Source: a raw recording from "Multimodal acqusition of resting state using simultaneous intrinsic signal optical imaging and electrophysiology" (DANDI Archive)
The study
Over 35 sessions, the sensorimotor cortex of two anaesthetised squirrel monkeys was recorded at rest by intrinsic signal optical imaging and, simultaneously, a 32-channel linear electrode array. The collection allows spontaneous blood-related fluctuations to be compared with local neural activity.

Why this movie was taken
It is one resting session from adult male monkey W (6 years), array in motor/premotor cortex, no stimulus. No dye is used: 630 nm light reflected from the surface is followed. Left: a still reference photo of the surface vessels, repeated in every frame. Right: reflectance change (dR/R), mid-gray none, darker usually more deoxygenated haemoglobin, brighter less; fixed contrast ±0.052%. This is a slow, indirect sign of neural activity and does not resolve cells. Harsh black-and-white speckle is likely glare, electrode or noise. The clip is an excerpt (raw frames 1181-1500 of 1810, acquired at 2 Hz), two averaged per frame, so 1 s apart, 0-159 s; 0.7 px smoothing. The authors' data were already processed, apparently filtered to slow fluctuations. No motion correction was added. Scale and orientation are not recorded; the electrode trace is not shown, and areas and vessels are unlabelled.

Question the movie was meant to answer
Without a stimulus, does reflectance change over the cortical surface and its vessels, and if so where, when and how?

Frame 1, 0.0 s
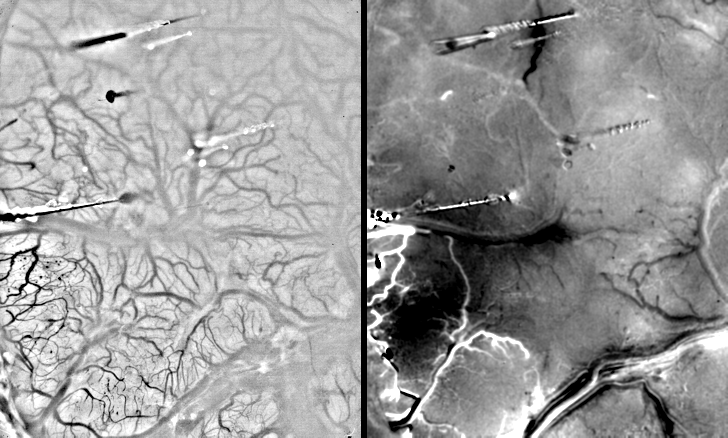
The exposed sensorimotor cortex of an anaesthetised squirrel monkey is filmed through its own blood. Surface arteries feed capillary beds around neurons and glia, and veins drain them. Active neurons consume oxygen, and signals from neurons and astrocytes relax arteriolar muscle, so inflow usually overshoots demand and washes out deoxyhaemoglobin. At 630 nm deoxyhaemoglobin is the main absorber, so reflectance follows the balance of oxygen use, flow and blood volume. Arterioles also oscillate on their own (vasomotion, about 0.1 Hz in other work). With no stimulus, the recording asks whether this balance still drifts, and where.

The cortex is already uneven. A broad patch of tissue between the branching vessels near one edge reflects less than its baseline, probably holding more deoxygenated blood, while the vessel trees beside and below it reflect more, suggesting fresher or less blood in them. A dark band also follows the large vessel beside the patch, whereas most remaining parenchyma sits near baseline. Vessel and tissue are thus in opposite states locally. Paired light and dark stripes along the largest trunk could instead reflect a calibre change or slight brain movement. One frame cannot show direction of change, or separate neural drive from vasomotion.

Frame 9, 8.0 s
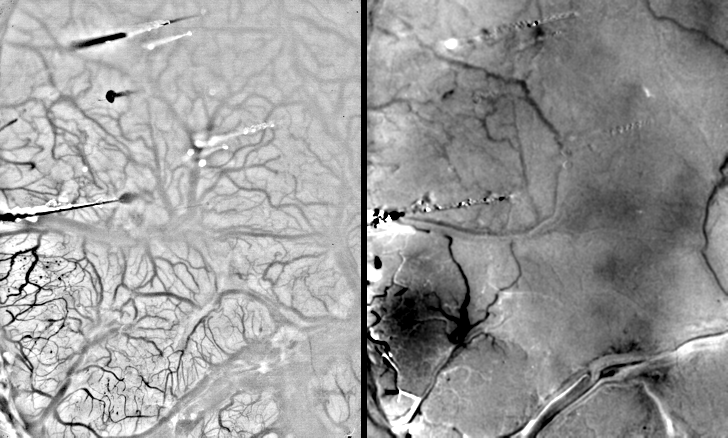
The cortical circulation reverses within a few seconds, and here the vessels change before the tissue does. The dark patch lightens only slightly until about 5-6 s and then deepens again to nearly its starting level by 8 s, in a smaller core, while the dark band along the large neighbouring vessel fades. The long vessel beside the patch brightens further until about 3-4 s, then flips to dark between 5 and 7 s. A dark strand of the trunk next to the bright tree was already growing at 2-5 s, and by 8 s darkness has extended from the junction into a branching network.

These dark vessels may be veins receiving deoxygenated blood from capillaries that have been dark since the start, while the fine bright branches still crossing the patch may be arterioles. But vessels that flip while the tissue is still dark could equally be dilating arteries, with more blood in the light path. Vessels far from the patch also turn dark, and central parenchyma darkens mildly, so the change is not confined to the patch. Whether the whole cortex shares it cannot be told, because the average over the field stays close to zero in every frame, as if any common swing had been removed. Contrast at the electrode shafts falls too, so slight movement may contribute.

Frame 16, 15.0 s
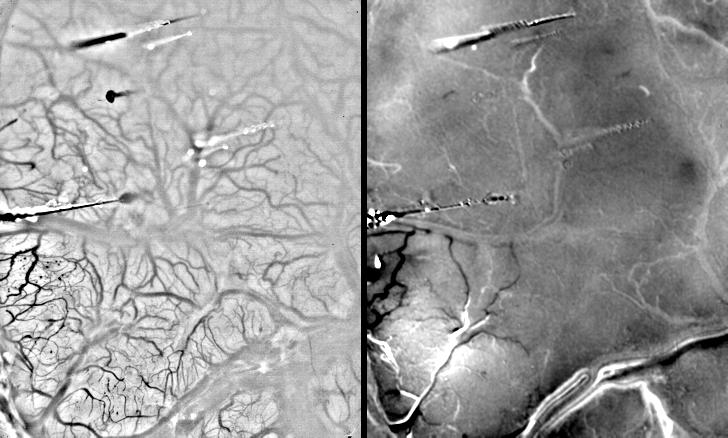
The cortex enters the opposite phase, with fresher blood probably refilling the patch. The patch keeps a dark core until about 11 s, but by 12 s the tissue around the vessel junction is brighter than baseline, and most of the patch follows by 13-15 s. The upper tree stays strongly dark through 12 s; its junction brightens at 13-14 s, while the upper tributaries fade but stay dark.

The lower trunk is not one uniform channel. A strand on its patch side is already bright by 10 s, before the patch tissue crosses its baseline, whereas a thin strand beside it stays dark until 14-15 s. The trunk therefore probably holds two vessels, or two unmixed streams in one vein. Only the later strand has the lag behind tissue expected of venous drainage; narrowing of a vessel could also lighten it.

A vessel at the patch's edge, bright at 8 s, darkens from 9 s and is broadly dark by 12 s. It is therefore probably another, later-phased vein, so not all the bright branches I called possible arterioles fit that label.

A vessel near the upper shaft flips from dark to bright by about 10 s while the large lower vessel loses its brightness, and much parenchyma stays mildly dark. A vascular oscillation with regional delays is plausible; changing shaft contrast keeps movement possible.

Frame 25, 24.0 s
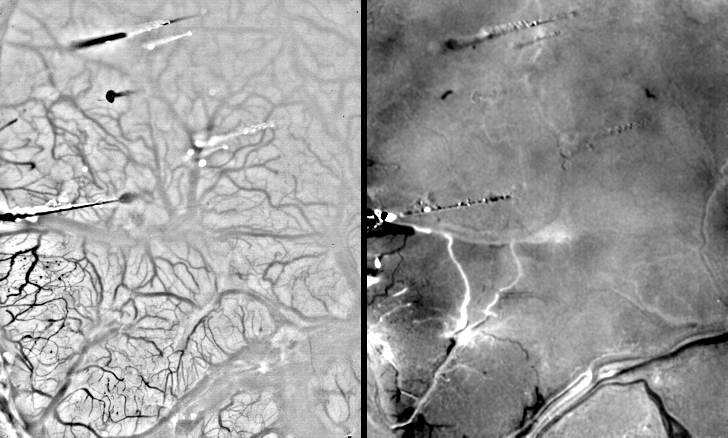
The patch loses its oxygen surplus first, while the washout is still passing through its vessels. The bright tissue fades between 16 and 20 s and is near or slightly below baseline by 24 s, so local supply no longer exceeds demand. Along the tree, the upper branches turn from dark to bright between 16 and 20 s, starting at the junction and moving toward the large vessel, where a short segment then brightens. The lower trunk dims over the same seconds, and a dark segment appears just below the junction at 22-24 s.

This order suggests I was wrong to call the upper branches tributaries: they may be outflow paths carrying fresher blood away from the junction. A vasomotor wave or calibre change moving along an artery could give the same sequence.

Tissue beside the tree darkens from 18 s, while central parenchyma recovers toward baseline. A distant vessel flips from bright to dark between 21 and 24 s, so phases still differ regionally. Contrast at the upper shaft reverses again, so movement remains possible.

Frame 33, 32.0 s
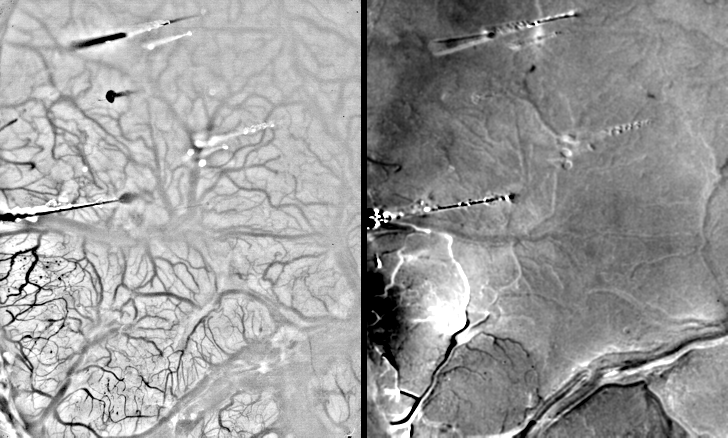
The patch swings back into oxygen debt and is then resupplied, this time from the vessel junction inward. Its tissue darkens steeply between 25 and 28 s, so consumption probably outruns flow, or venous blood pools there. From 29 s the tissue beside the junction brightens, and by 31-32 s this bright zone has spread across the patch, leaving the dark core only at its far side.

The upper branch and the fine twigs entering the patch stay bright throughout the dark phase, before the surrounding tissue brightens. This favours feeding arterioles over the outflow paths I suggested at 24 s. The lower trunk darkens from the junction downward and is dark along most of its length by 32 s, as expected if a vein is draining deoxygenated blood.

The two brightenings, near 12 and 31 s, are about 20 s apart, slower than typical vasomotion, though filtering could shape that rhythm. The distant large vessel near the electrode also turns from bright to dark, while most central parenchyma changes little, so the strongest swing remains local.

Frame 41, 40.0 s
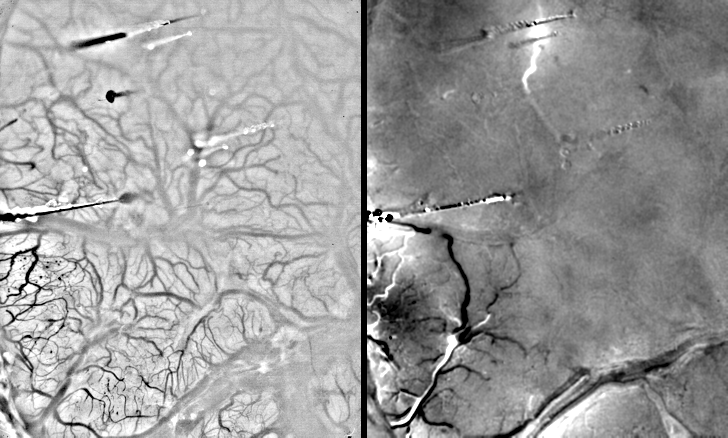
The patch reaches its peak and then spends its oxygen surplus, and the fresher blood appears to leave through its veins. Its tissue is brightest at about 34 s and is fading by 36 s, returning to baseline by 37-38 s, while fine vessels within it stand out bright from 35 s and converge on the junction. By 39-40 s the lower trunk has flipped from dark to bright, and the patch tissue is dark again, so demand probably exceeds supply once more. This order, tissue, then small vessels, then trunk, suggests venules feeding a vein, so at least some of the twigs I called feeding arterioles at 32 s are probably venules.

The long upper branch darkens from the junction outward between 35 and 39 s, after the lower trunk did. That revives the outflow reading from 24 s, though a travelling calibre change would look similar.

Central parenchyma darkens mildly and recovers by 40 s, while a distant vessel near the upper shaft flips from dark to bright between 37 and 39 s. Regional timing therefore still differs. The patch's dark phases are now only about 12 s apart, so its rhythm is irregular.

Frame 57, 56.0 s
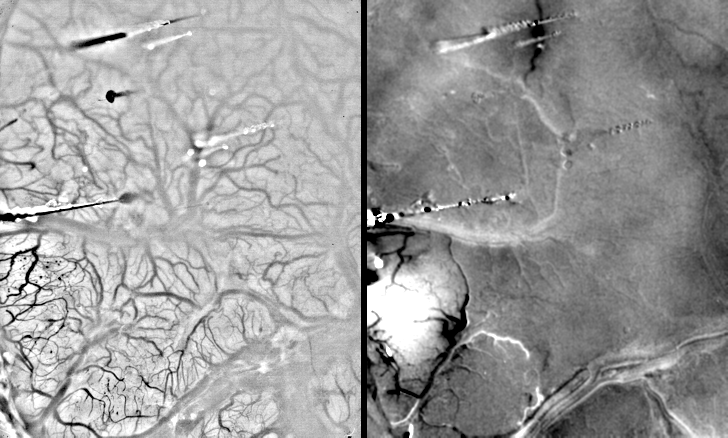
The patch gets its strongest reoxygenation so far, next to tissue that has turned dark. From 43 to 45 s the junction and lower trunk carry bright, fresher blood, but this fades by 48 s as the tissue around them darkens. Between 48 and 51 s the patch turns intensely bright, so inflow probably exceeds consumption, although the reflectance change involved is only about 0.05%. A dark halo surrounds the junction and the upper branch darkens again. The bright zone then expands toward the junction, and the lower trunk turns dark by 56 s, plausibly carrying blood from the halo.

Resupply now spreads toward the junction, the reverse of 31 s, so the junction is not a fixed source. The upper branch lightens first near the junction by 43 s, but first at its far end by 56 s. Steady one-way outflow would not switch ends, so this weakens my outflow reading and favours local calibre changes or mixed inputs.

The large vessel and distant branches brighten together at 43-45 s and again by 56 s, which suggests a shared vascular drive, but the vessel near the upper shaft flips from bright to dark at 54-56 s. Shaft contrast also flips, so movement may contribute.

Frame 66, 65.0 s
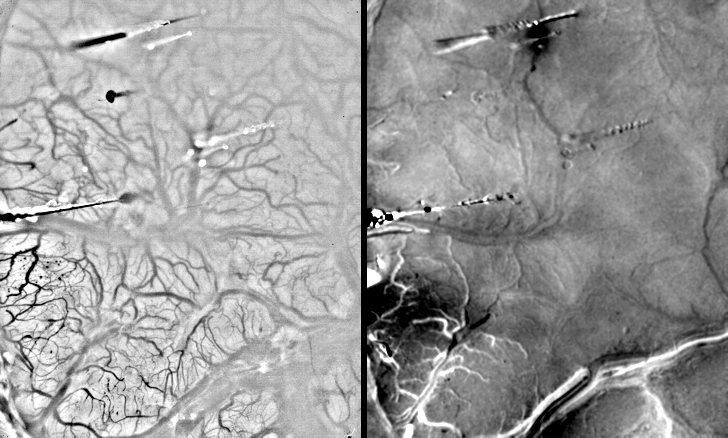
The patch swings from its largest oxygen surplus to deep deficit, while the surplus appears to wash out through its vessels. The tissue stays intensely bright until about 59 s, shrinks at 60 s, fades at 62 s and is strongly dark by 65 s. Inflow has probably fallen below demand, though filtering could exaggerate this undershoot.

The upper branch flips bright by 58 s, the fine vessels in the patch by 62 s, and most of the lower trunk by 64-65 s. Bright branches now converge on the junction while the tissue darkens, which best fits venous tributaries and weakens my outflow reading of the upper branch. However, the trunk's lower end brightens before its middle, and a short side branch at the junction turns dark, so inputs or calibre changes must differ locally.

Elsewhere, tissue near the upper shaft brightens transiently at 58-60 s. The central vessel and a distant branch darken as the large lower vessel brightens, so regional phases diverge. This does not rule out an additional whole-cortex swing: the average over the field hardly changes, as if a common signal had been subtracted, and such a swing would then be invisible.

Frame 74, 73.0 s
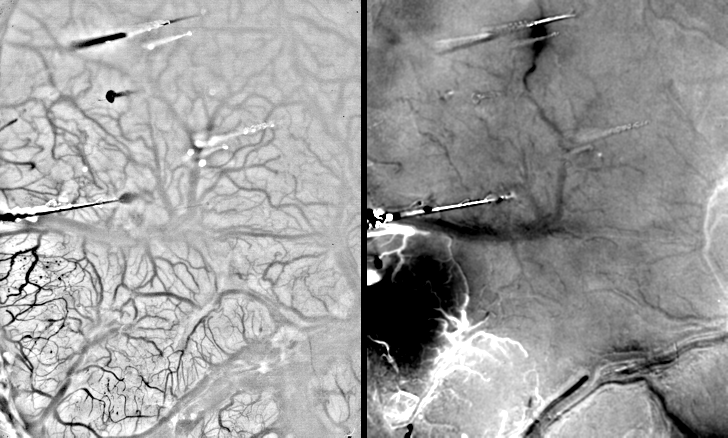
The patch falls into its deepest oxygen deficit so far, while the vessels beside it carry the freshest-looking blood. Dark tissue fills the patch from 66 s, engulfs its bright twigs by 68 s and spreads to the upper branch. It then exceeds the display range, so its true depth is unknown. Probably consumption outruns inflow across one supply territory.

The junction brightens at 69-70 s, and by 73 s brightness fills the upper branch, the trunk and most of the formerly dark side branch. Tissue across the trunk from the patch also brightens, so the trunk may drain that better-supplied side. But a trunk draining mainly the patch should have darkened by now, which weakens my washout reading. Constriction of feeding arteries could instead lighten vessels while starving tissue.

Meanwhile the central vessel and its tributaries darken, the large lower vessel loses most of its brightness, and the vessel at the far edge turns from dark to bright. Regional phases still diverge.

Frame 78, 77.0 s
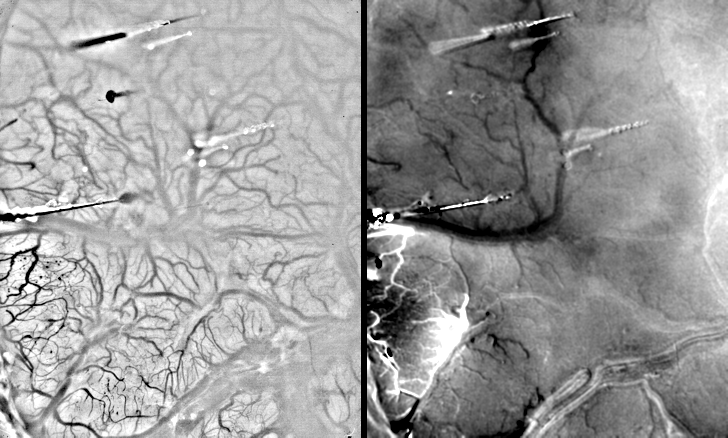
The patch climbs out of its deep deficit while the tissue across the trunk loses its surplus, so the two sides are probably supplied by territories in opposite phase. Reoxygenation advances into the patch from the junction and from its margins. Bright twigs emerge in its upper part by 75-76 s, before the tissue around them lightens, and only a small dark core remains at 77 s. Twigs leading tissue favours arteriolar inflow here, although narrowing venules could look similar.

Across the trunk, the tissue and its branches fade together from 73-74 s, and both cross to dark within the same second, near 76-77 s. The branches therefore do not follow the tissue, and their timing cannot separate venules draining an undersupplied bed from arterioles changing with it. The trunk dims about a second later, which is compatible with drainage from that side. My treatment of this tree as one feeding or draining unit was too simple, since its two sides now diverge.

The central vessel and its tributaries darken steadily with the surrounding parenchyma, while far-edge tissue brightens, suggesting a broader regional redistribution. Pale edging along the central vessel leaves dilation or slight movement possible.

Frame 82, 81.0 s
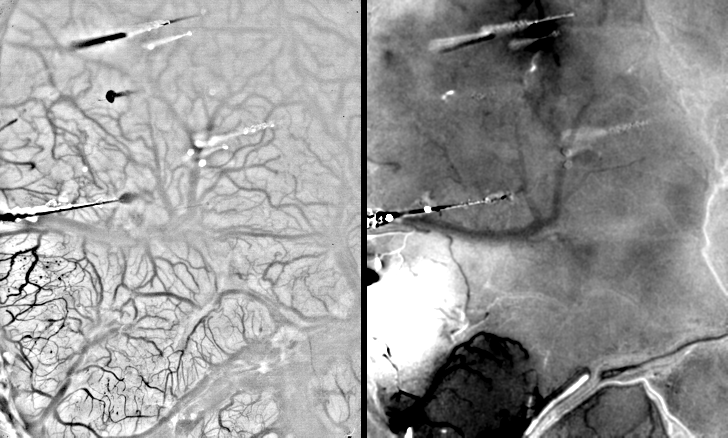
The patch overshoots from deficit into its widest oxygen surplus so far, while the territory across the trunk falls into a deep deficit. The last dark core is gone by 78 s and the patch is beyond the display range by 79 s, so its true peak and the twigs inside it are hidden. A rapid rise in inflow is likely, though filtering may exaggerate the rebound.

Across the trunk, the branches become strongly dark at 78-79 s and the tissue between them deepens until 81 s. Much of the branch signal is already beyond the display range by 79 s, so which of the two bottoms first is hidden, and the venule reading is neither helped nor hurt; vessel dilation, with more blood in the light path, could contribute. The lower trunk darkens with that side and the upper branch darkens toward the junction, so neither simply follows the patch. Blood diverted between neighbouring territories is possible but unproven.

The central vessel recovers toward baseline as tissue near the upper shaft stays dark, so regional phases remain separate.

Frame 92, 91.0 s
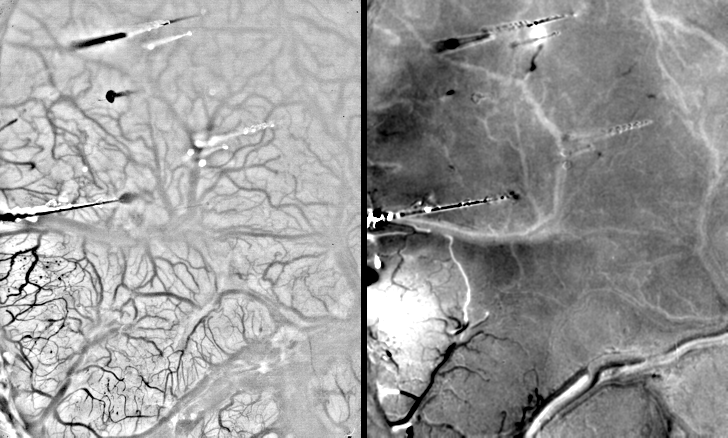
The territory across the trunk recovers from its oxygen deficit before the vessels beside it do. Its tissue lightens steadily from about 83 s, starting away from the junction, and is near baseline by 91 s, while its branches stay strongly dark until about 89 s and, like the lower trunk, are still dark at 91 s. Tissue leading vessels fits venules and a vein still clearing deoxygenated blood; persistent dilation could look similar.

Around the junction, vessels turn strongly dark at 83-84 s and a dark halo spreads into the patch until about 86-88 s, then retreats. The patch remains beyond the display range but shrinks to a smaller core, with dark twigs around it, so its surplus is being eroded from the junction side.

The upper branch flips from dark to bright from the large vessel toward the junction between 84 and 91 s, a progression of fresher blood or narrowing. The large and central vessels also brighten from 86 s, suggesting a shared vascular drive, though pale vessel edges and changing shaft contrast keep calibre change or movement possible.

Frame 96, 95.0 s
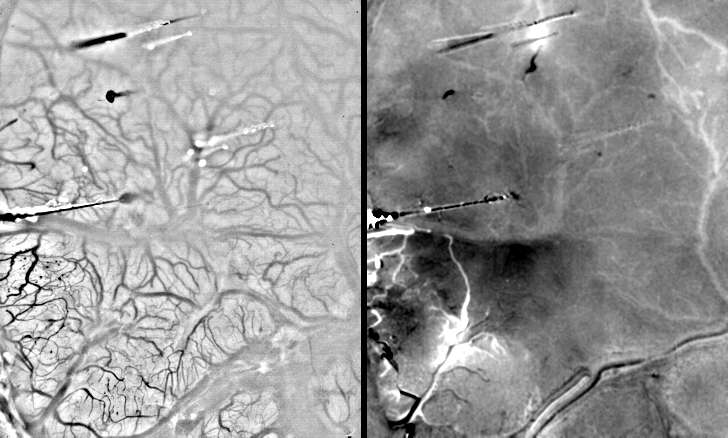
The patch spends its surplus from the core outward, and the fresher blood seems to pass on into its vessels. Its intensely bright tissue dims from 92 s and a dark core forms by 95 s, so inflow has probably dropped below consumption. I had the surplus eroding from the junction side, but the junction is now the brightest region.

There, the halo reverses: tissue around the junction brightens by 93 s while the trunk crossing it is still dark, then the trunk brightens from the junction downward, leaving only its lowest end dark at 95 s. Tissue leading trunk again favours venous drainage, though spreading vessel narrowing could look similar. A branch in the upper patch also flips from dark to bright as nearby tissue darkens, like a venule clearing the surplus. One side branch across the trunk stays dark, so its input differs.

Tissue below the large vessel darkens as that vessel and the central one fade, while the far-edge vessel stays bright, so regions remain out of phase.

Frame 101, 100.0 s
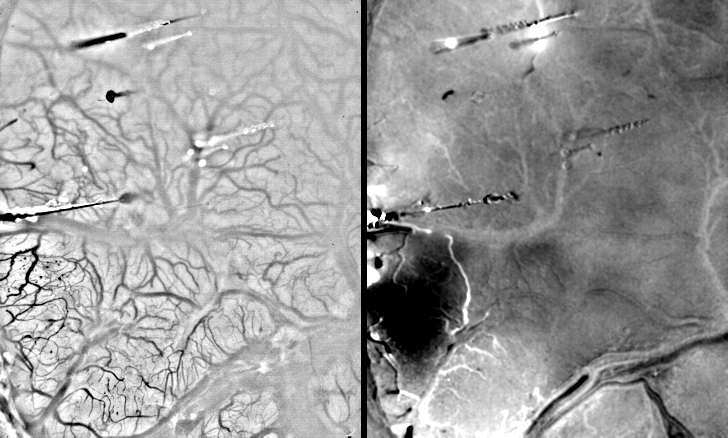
The patch plunges into a second deep oxygen deficit while the territory across the trunk gains fresher blood, repeating the opposition seen near 73 s, roughly 28 s later. Inflow to the patch has probably fallen below consumption: its dark core passes the display range by 97 s and spreads toward the junction until 100 s, hiding its true depth. Across the trunk, tissue brightens steadily and the side branch that stayed dark at 95 s turns bright by about 98-99 s, so its input was delayed rather than lastingly different.

Brightness reaches the trunk's lower reach by 97-98 s, then the junction dims first, as expected if fresher blood drains downward ahead of blood from the deprived patch. The upper branch stays bright as the patch darkens around it, so it does not simply carry patch blood; sustained narrowing is an alternative.

The central vessel brightens and tissue beneath the large vessel recovers, while the far-edge vessel fades and a branch below the large lower vessel darkens. Changing shaft contrast leaves slight movement possible.

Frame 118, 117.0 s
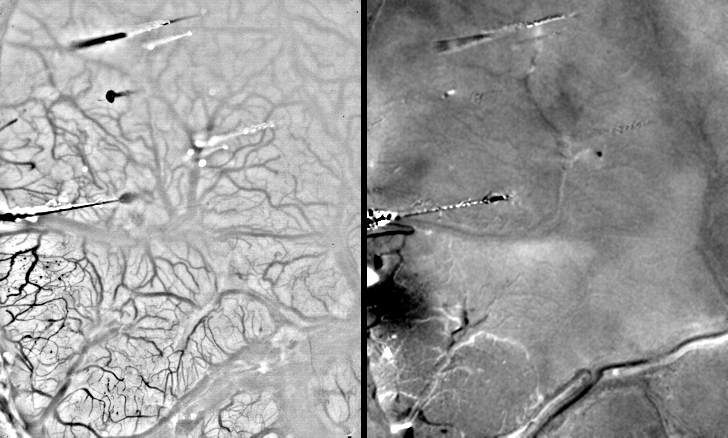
The patch fails to overshoot this time: it recovers only partly, then returns to deep deficit. Its core lightens by 106-108 s, darkens again by 111 s and is beyond the display range from about 111 to 116 s, some 13-14 s after the last trough, before shrinking by 117 s. The rhythm therefore remains irregular.

The upper branch turns dark from the junction outward between 103 and 106 s, just as patch tissue recovers, narrows by 111 s, and is bright along its length by 114 s, when the patch is at its darkest. In this episode that opposition, also present at 100 s, suits a feeding artery: dilation puts more absorbing blood in the vessel and resupplies tissue, while constriction does the reverse. But branch and patch were both bright at 58-62 s and again at 87-92 s, so opposition is not their rule and the label stays open. Delayed venous outflow remains possible, since dark twigs outlast tissue darkness at 106-108 s.

The lower trunk is bright while the upper branch is dark, so they behave as separate vessels. Branches across the trunk brighten strongly at 111-114 s, again opposite the patch.

The far-edge vessel and its tributaries darken by 106 s, while near the upper shaft brightness and then darkness progress along a vessel. In anaesthetised rats slow vasomotion can run as a travelling wave along surface arteries, largely independent of neural firing [PMC12715225], so a travelling vascular change is plausible here.

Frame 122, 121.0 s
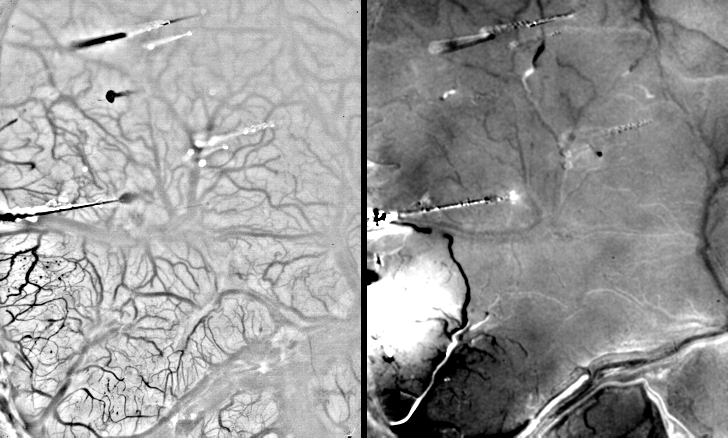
The patch leaps from deep deficit into surplus as the territory across the trunk falls into deficit, an opposition as abrupt for the patch as at 77-79 s, though the far side falls less deeply. The patch's dark core is gone by 118 s and its tissue passes the display range by 119-120 s, while across the trunk branches flip from bright to dark by 119 s and tissue deepens until 121 s.

The upper branch darkens within about 2 s, first near the junction, then along its length to the large vessel, as the patch brightens. That again fits a dilating artery feeding the patch. In the lower trunk, a narrow strand on the patch side is bright while the strand and tissue beside it turn dark. The bright strand could be a constricting artery or a stream of fresher blood from the patch side, and its darker neighbour fits drainage from the territory across. The trunk's identity remains open.

The far-edge vessel stays dark, a vessel near the upper shaft splits into dark and bright segments, and a branch below the large lower vessel brightens. The change is thus widespread, though whether one vascular event drives it is a guess; movement may exaggerate the vessel edges but hardly explains opposing tissue responses.

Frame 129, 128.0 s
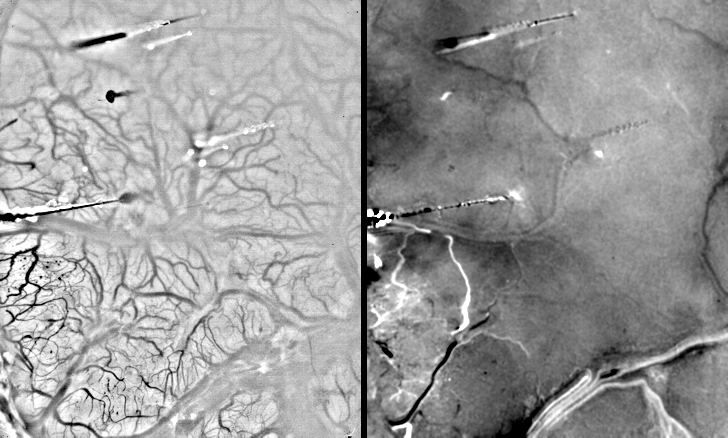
The neighbouring vessels flip before the two territories have finished responding. Until 124 s the patch remains beyond the display range with its upper branch dark. Between 124 and 126 s that branch turns bright, most strongly near the junction, while the patch core is still saturated; the patch then dims but is still clearly brighter than baseline at 128 s, most of all in its core, with bright twigs standing out. An artery constricting from the junction outward and cutting inflow would give this order.

The lower trunk does the opposite, dimming from 122 s and with a fully dark strand by 126 s as the territory across it recovers about half of its deficit, as a dilating feeder would. However, veins clearing the earlier surplus and deficit would also lag like this, so timing does not settle vessel type.

Tissue below the large vessel darkens from 123 s while its fine branches brighten, then fade. The paired dark and bright segments near the upper shaft disappear by 127 s, so vascular change extends beyond these two territories.

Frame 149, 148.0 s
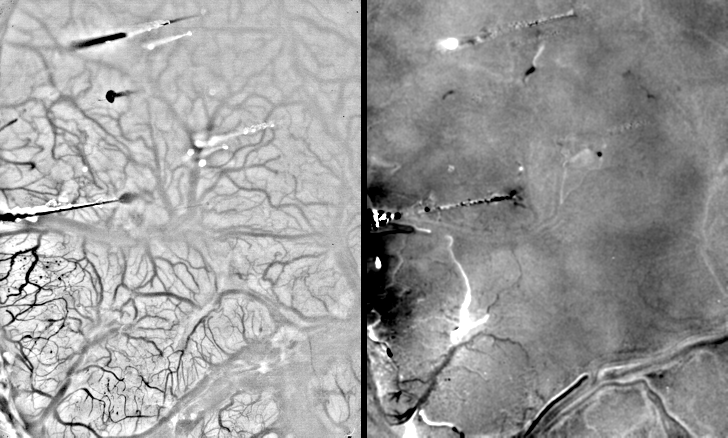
The tissue around the junction becomes a centre of oxygen swings distinct from the patch. A strong darkening envelops the junction and lower trunk at 131 s, contracts to a dark focus by 135 s and is nearly gone by 138 s as the trunk brightens. Since tissue darkened with the trunk instead of being resupplied, my dilating-feeder reading of the trunk weakens; venous outflow or pooling fits better.

The patch keeps bright twigs at 131 s, darkens with them to a moderate trough near 137 s, then rises to a small surplus at about 142 s, is back at baseline by 145 s, and darkens again from its outer edge by 148 s. These swings are smaller than those between 65 and 126 s. Meanwhile the upper branch darkens near the junction at 141 s and is intensely bright by 148 s. This again fits an artery dilating, then constricting, but brightness spilling into junction tissue suggests fresher blood there too.

The large vessel brightens by 135 s and the far-edge vessel by 141-145 s, while the dark loop near the central vessel clears only by 145 s. Regional timing still differs; reversed shaft contrast keeps movement possible.

